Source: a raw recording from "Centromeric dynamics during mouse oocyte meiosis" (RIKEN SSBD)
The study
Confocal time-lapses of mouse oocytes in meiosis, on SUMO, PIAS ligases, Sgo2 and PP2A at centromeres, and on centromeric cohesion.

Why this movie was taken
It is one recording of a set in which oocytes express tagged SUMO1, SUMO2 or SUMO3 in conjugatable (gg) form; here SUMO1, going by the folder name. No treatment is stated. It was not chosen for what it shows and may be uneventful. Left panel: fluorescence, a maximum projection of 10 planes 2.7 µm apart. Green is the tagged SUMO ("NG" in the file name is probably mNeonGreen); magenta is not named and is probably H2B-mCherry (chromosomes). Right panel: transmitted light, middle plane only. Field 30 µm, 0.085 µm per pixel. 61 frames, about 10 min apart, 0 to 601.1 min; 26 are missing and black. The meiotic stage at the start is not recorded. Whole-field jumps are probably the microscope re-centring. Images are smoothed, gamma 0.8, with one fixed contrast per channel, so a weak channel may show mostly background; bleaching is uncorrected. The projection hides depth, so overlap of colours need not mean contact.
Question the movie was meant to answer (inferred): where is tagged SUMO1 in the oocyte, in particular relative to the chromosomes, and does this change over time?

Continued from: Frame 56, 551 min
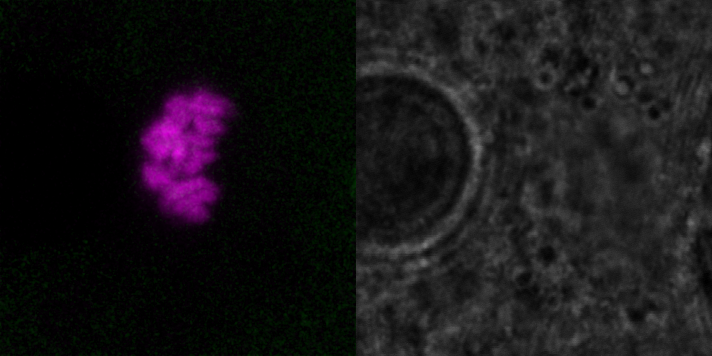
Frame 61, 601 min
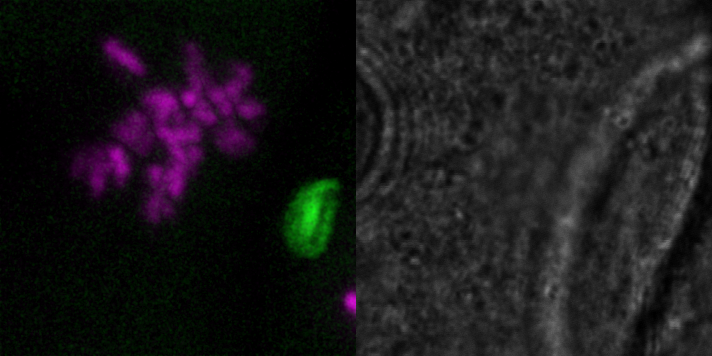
The oocyte has probably entered prometaphase II, with a second spindle now pushing and turning its retained chromosomes. The mass closes into a crescent again at 561 min, opens from one end by 571 min, and by 591 to 601 min has scattered over about 14 to 15 µm each way. Many rods and lobed bodies separate, and one rod stands apart at 601 min. These should be sister-chromatid pairs, but the blur cannot show whether all sisters remain joined. There is no metaphase II plate.

The SUMO1 enrichment over the chromosomes drops sharply by 561 min and is gone by 571 min, before they scatter, so it did not persist into prometaphase II. No centromeric focus appears.

A strongly SUMO1-rich body, about 4 by 7 µm, lies beyond the oocyte margin on the polar-body side. It is already at the field edge at 561 min and is fully in view at 601 min, so its formation was not seen. In sister oocytes of this set, with SUMO1 or SUMO2, a crescent or streak appears between the two chromosome sets, at the division plane, and similar bodies follow nearby. That makes a midzone or midbody-derived structure more likely than an empty nucleus, though its streaks and bright rim do not identify it. Its brightness makes bleaching alone an unlikely reason for the lack of SUMO1 on the chromosomes.

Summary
This oocyte resumed meiosis I and divided with its chromosomes kept condensed. At 0 min tagged SUMO1 filled the intact germinal vesicle, with extra signal over chromatin, the rim and internal sheets. By 10 min the envelope had become permeable and SUMO1 had drained out, probably diluting into the much larger cytoplasm. Chromatin gathered by 20 to 30 min, then condensed and separated into bivalents by about 90 to 110 min. SUMO1 strands beside the chromosomes at 140 to 160 min collapsed into clumps, then into a few round bodies that faded by about 360 min. Increasingly parallel bivalents from 190 min suggest that a bipolar spindle formed and pulled homologs toward opposite poles. Alignment was slow, and the column was still staggered at 461 min. Between 471 and 521 min, with the onset hidden by missing frames, homologs separated and polar body extrusion began, consistent with separase cleaving arm cohesin. SUMO1 was then enriched over the retained chromosomes, and lost by 561 to 571 min. No nucleus re-formed around them; they scattered by 591 to 601 min, probably in prometaphase II. Spindle, centromeres, membranes and cohesin were not labelled.

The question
The movie largely answers this. SUMO1's distribution clearly changes: it is nuclear and partly chromatin-associated at 0 min, then mostly lost by 10 min. Patches over chromatin shrink to four foci at 60 min and are gone by 90 min. During prometaphase I distinct signal is mainly on curved strands, clumps and round bodies whose positions do not follow individual chromosomes, while a faint haze fills the granule-poor spindle region. At 521 to 551 min SUMO1 is enriched over the retained chromosomes in broad patches, beyond what bleed-through would give. No consistent centromeric focus appears through 601 min. This does not exclude weak centromeric SUMO1, because the signal is near background, chromatin may mask it, and centromeres are unmarked. Free and conjugated SUMO1 cannot be distinguished.

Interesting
1. The strands, clumps and round bodies may be one structure, a SUMO1-bearing sheet that collapses. In sister SUMO1 oocytes the nuclear rim breaks into similar sheets and bodies. SUMO1-modified RanGAP1 on pore-bearing membrane is a good candidate, since it occupies nuclear pores and annulate lamellae in HeLa cells (PMC4671610). Two bodies flanking the bivalents at 301 to 311 min resembled poles, but a third did not fit. Confidence is moderate; co-imaging RanGAP1, a nucleoporin and pericentrin would test it.

2. SUMO1 returns transiently to the retained chromosomes after anaphase I and leaves before they scatter. Sister oocytes also show a rise after division. Conjugation may recover while CDK1 activity is low. Confidence is moderate that it happens and low on the cause. Comparing a non-conjugatable SUMO1 through anaphase would test it.

3. A bright SUMO1 body lies on the polar-body side, separate from chromatin, by 601 min. Sister oocytes with SUMO1 or SUMO2 show a crescent or streak at the division plane and similar bodies nearby, so midzone or midbody material is favoured over an empty nucleus. Tubulin, lamin and nucleoporin staining would separate these.

4. Anaphase followed within 50 min of a staggered alignment. The first meiotic division is reported to tolerate rare misaligned bivalents (PMC3898714), but confidence here is low, because frames are missing and tilt could mimic staggering. Faster imaging with Mad2, kinetochore and spindle markers would test this.

